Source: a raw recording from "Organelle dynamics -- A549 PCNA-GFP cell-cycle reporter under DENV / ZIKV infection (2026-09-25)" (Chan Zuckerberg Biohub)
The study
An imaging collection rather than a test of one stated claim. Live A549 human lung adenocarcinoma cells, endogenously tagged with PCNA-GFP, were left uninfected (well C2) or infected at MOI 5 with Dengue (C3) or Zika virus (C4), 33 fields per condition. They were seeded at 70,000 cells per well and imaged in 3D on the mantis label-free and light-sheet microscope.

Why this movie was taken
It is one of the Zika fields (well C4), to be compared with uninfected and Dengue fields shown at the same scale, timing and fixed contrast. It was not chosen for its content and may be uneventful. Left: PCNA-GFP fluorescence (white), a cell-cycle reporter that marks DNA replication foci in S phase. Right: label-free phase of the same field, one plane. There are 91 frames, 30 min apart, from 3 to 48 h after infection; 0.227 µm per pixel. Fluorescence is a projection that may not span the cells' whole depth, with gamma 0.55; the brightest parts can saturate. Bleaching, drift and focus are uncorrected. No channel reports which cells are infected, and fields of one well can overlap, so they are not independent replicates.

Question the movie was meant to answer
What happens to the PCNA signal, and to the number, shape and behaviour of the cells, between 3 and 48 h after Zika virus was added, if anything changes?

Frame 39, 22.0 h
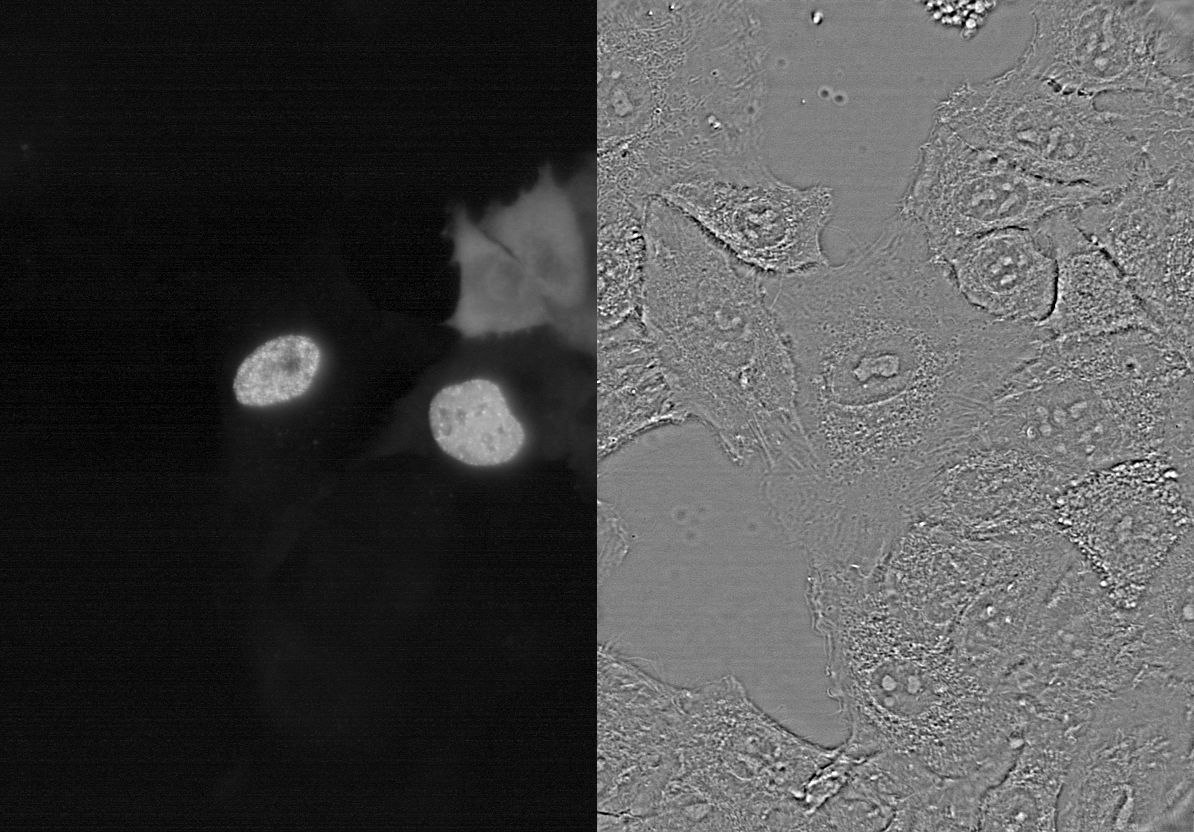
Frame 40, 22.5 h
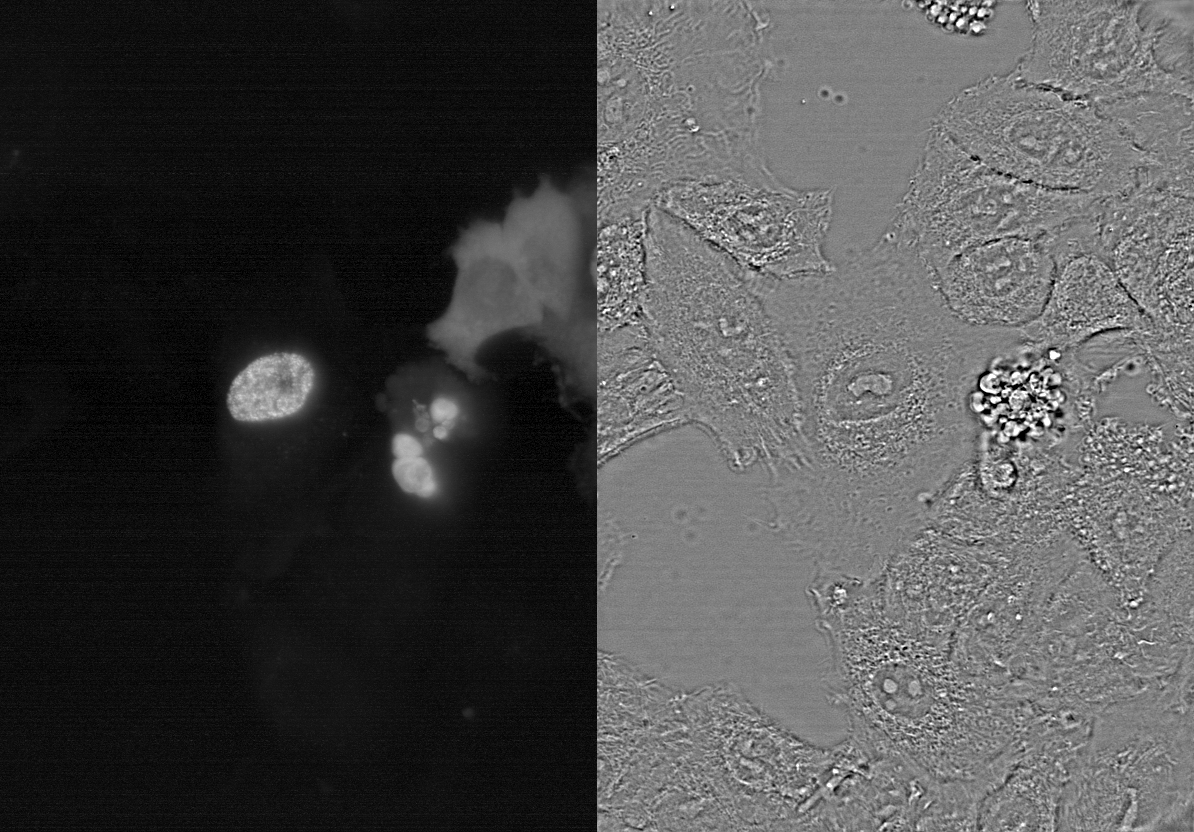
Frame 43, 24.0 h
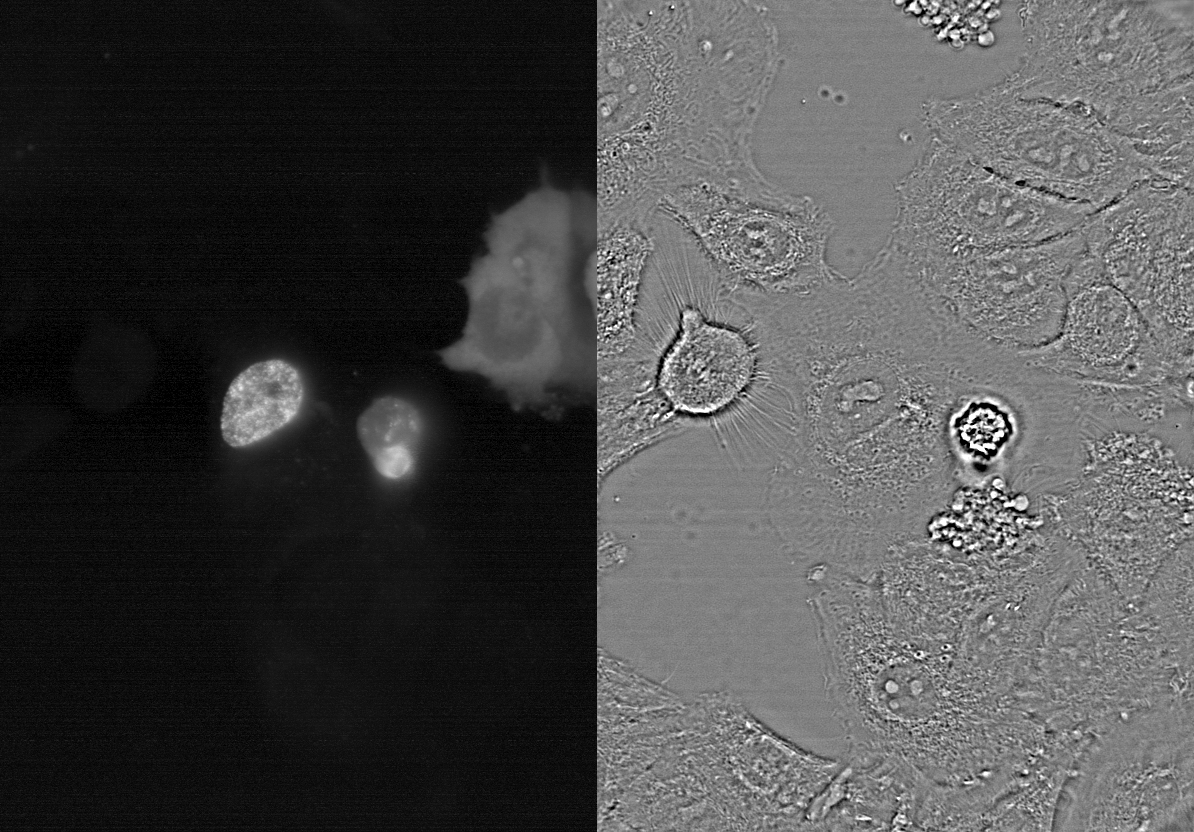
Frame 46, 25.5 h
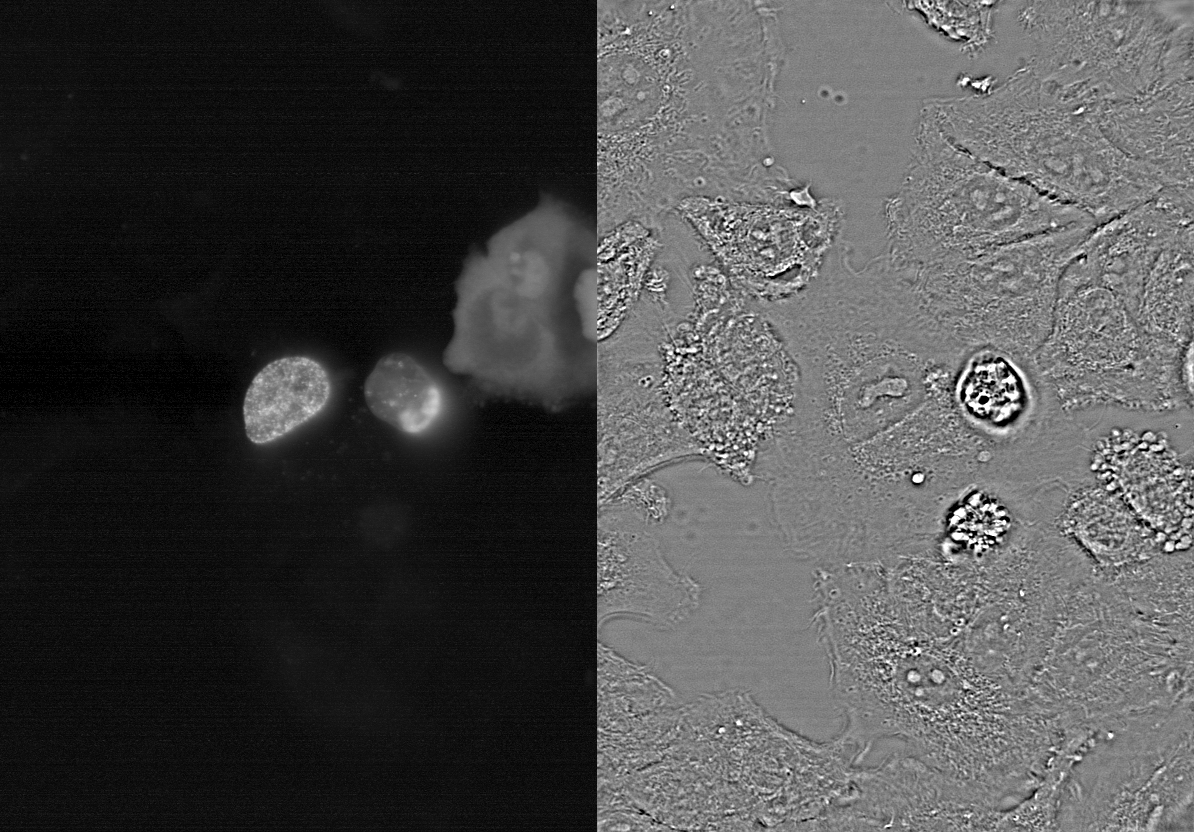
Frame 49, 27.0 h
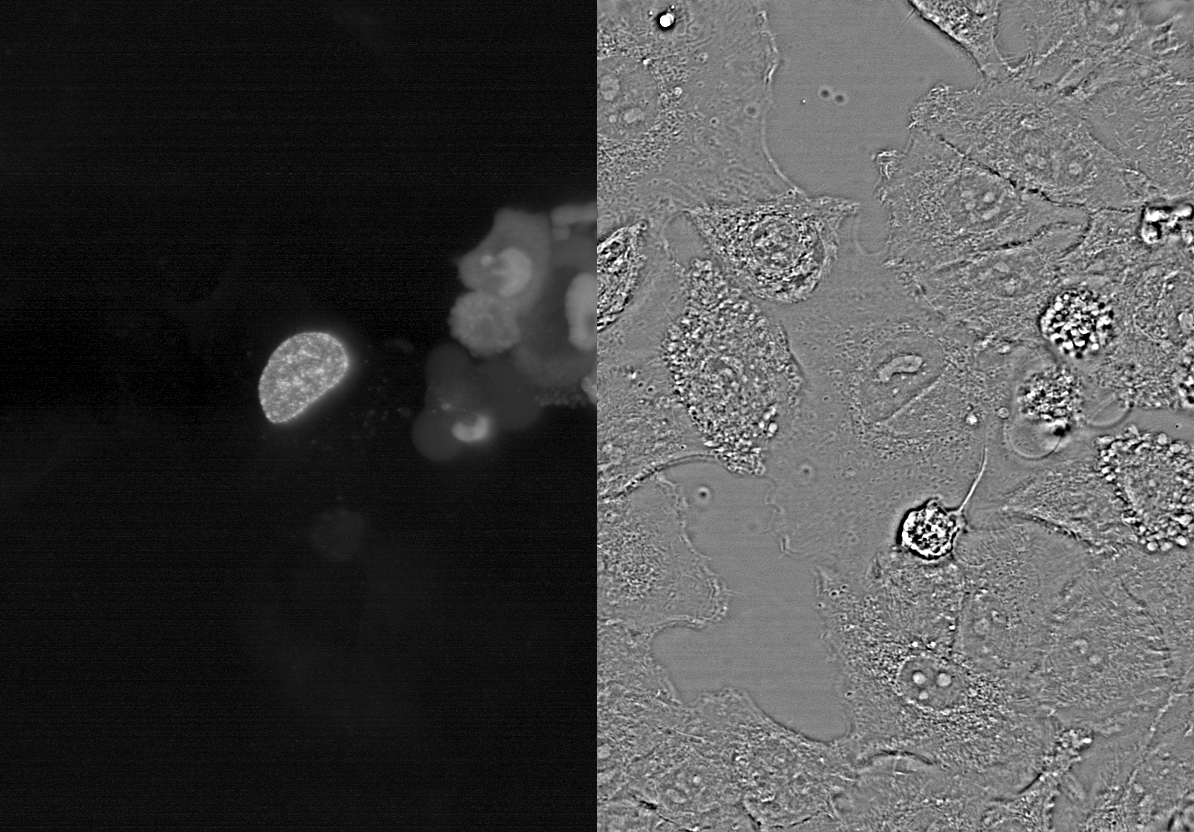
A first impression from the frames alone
Two S-phase cells lose their replication foci just before dying, without reaching the coarse late-S pattern. Seen: fine puncta and rim foci fade to nearly smooth PCNA within about 30–60 min, and within another 30 min the nucleus fragments (first daughter) or shrinks (elongated cell). The neighbour that completed S instead passed through large coarse clusters (18.0–18.5 h) before becoming smooth, then divided. Known: smooth PCNA after foci normally means S phase has ended. Inference: clamps may come off as replication is abandoned, so loss of foci could be an early sign of commitment to death. A fast S-phase finish missed between frames is the main alternative. Two cells only.

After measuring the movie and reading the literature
Replication spots vanish just before two cells die
In a Zika-exposed culture, two cells copying their DNA lost most of their bright replication spots 30-60 minutes before they visibly collapsed, without the coarse clusters that 17 other measured cells showed as they finished copying; the exact sequence was not clearly repeated in five other movies.

Three tests that the interpretation needs could not be run: an S-phase death in uninfected cells (none in the one control movie opened), a measure of whether replication was complete, and markers of caspase and virus. One that was run came out against early commitment: two Dengue nuclei that went smooth without clear clusters lived on for about 6-9 h.

What is seen. Normally PCNA forms fine foci, then rim foci, then late clusters, and turns smooth at S exit. Two of the three S exits tracked here break that order. The first daughter entered S at 9.5 h and kept fine foci to 21.0 h. Over two frames its foci texture halved while area and total PCNA stayed constant; at 22.5 h the nucleus was in pieces. The elongated cell entered at 17.5 h, swelled 2.3-fold, lost most foci at 32.5 h and collapsed at 33.0 h. Phase shows no blebbing in the smoothing frames.

The missing coarse stage holds up: 17 of 17 other measured nuclei in six fields peaked at 0.177-0.333 on the coarse index, against 0.118 and 0.125 in the last focal frame of the two dying cells. Defocus is unlikely, since the elongated nucleus stayed focal while the daughter faded. The projection may not span the nucleus, so some depth effect in the swollen cell cannot be fully excluded; constant total signal and sharper nucleolar holes speak against it.

What is inferred. PCNA probably comes off stalled or abandoned forks as the cell begins to die; drug-stalled forks shed it within minutes (PMC11765805). The rival is S phase finished with an abnormal pattern: the daughter was focal for 11.5 h, as long as the two completers timed, and low-dose hydroxyurea erases mid/late patterns in cells that still finish (PMC3447815).

Counts. Collapse within an hour followed 2 of 4 clear exits without clusters, or 2 of 6 with two unclear cells, and 1 of 17 with clusters (Zika 0031). The two positives are the cells that raised the question, so this is not an independent test. None of the five other movies gives a clear repeat, and the uninfected one supplied only ordinary exits.

So: foci loss before collapse, without late clusters, is confirmed in two cells. Abandoned replication is plausible; early commitment to death is not shown; a Zika effect is untested. No paper accompanies the record, and searches found parts, not this timing.

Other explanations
(1) S phase finished with an atypical pattern, death soon after by coincidence or because S exit is a vulnerable time: about 0.3. FOR: focal times of 11.5 and 14.5 h are not short; low-dose hydroxyurea abolishes mid/late patterns while cells still complete S (PMC3447815); Dengue no-cluster exits survive; Zika 0031 cell dies right after a cluster-type exit. AGAINST: residual puncta; both cells collapse within 1 h. (2) Foci loss is just the first nuclear sign of ordinary apoptosis in any S-phase cell, not replication stress or virus: a version of the main explanation, about half of its weight; untested because no uninfected S-phase death was available. (3) Normal coarse stage missed between frames: <0.05; clusters usually last several frames. (4) Focus, depth, bleaching or projection: about 0.05. The projection may not span the nucleus, and swelling could dilute or move foci out of depth; against this, total signal is constant, nucleolar holes get sharper, the elongated nucleus kept its foci while the daughter faded. (5) Zika-specific effect: untestable; infection of these cells is unknown.

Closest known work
Nearest opened: PMC11765805 (passages). Same: live PCNA foci dissolve rapidly when replication stalls (half-time about 2.5 min) and reform on restart. Differs: hydroxyurea with or without ATR/ATM inhibition, no virus, reversible, not shown as a prelude to immediate death in the passages read. Also opened: PMC3447815 (passages). Same: live early/mid/late S staging by endogenous PCNA, and loss of mid/late patterns under low-dose hydroxyurea; differs: those cells complete S, no virus. Abstract only, not opened: PMC5464964 (endogenous PCNA cycle reporter), PMC9093132 (Zika, DNA damage and mitotic catastrophe), PMC5133962 (Zika, p53 and genotoxic stress). Left as new: only the timing, in two virus-exposed cells, of foci loss in the last 30-60 min before visible collapse without late clusters.

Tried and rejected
Rejected as causes of smoothing: field-wide defocus, PCNA degradation, nuclear shrinkage, saturation. A check failed on a missing module. Tracks were lost or jumped for the Dengue bottom nucleus and some touching nuclei, including the Dengue top-left nucleus, and output was cut off for the Dengue mid nucleus; the two Dengue no-cluster exits are judged by eye. Zika 0398 edge cell and the Dengue lobed nucleus were not counted as repeats: cropped or intermittent fading, death 2 h or more later. Not possible in this session: further movies (limit reached), an uninfected S-phase death, EdU, caspase, viral marker.

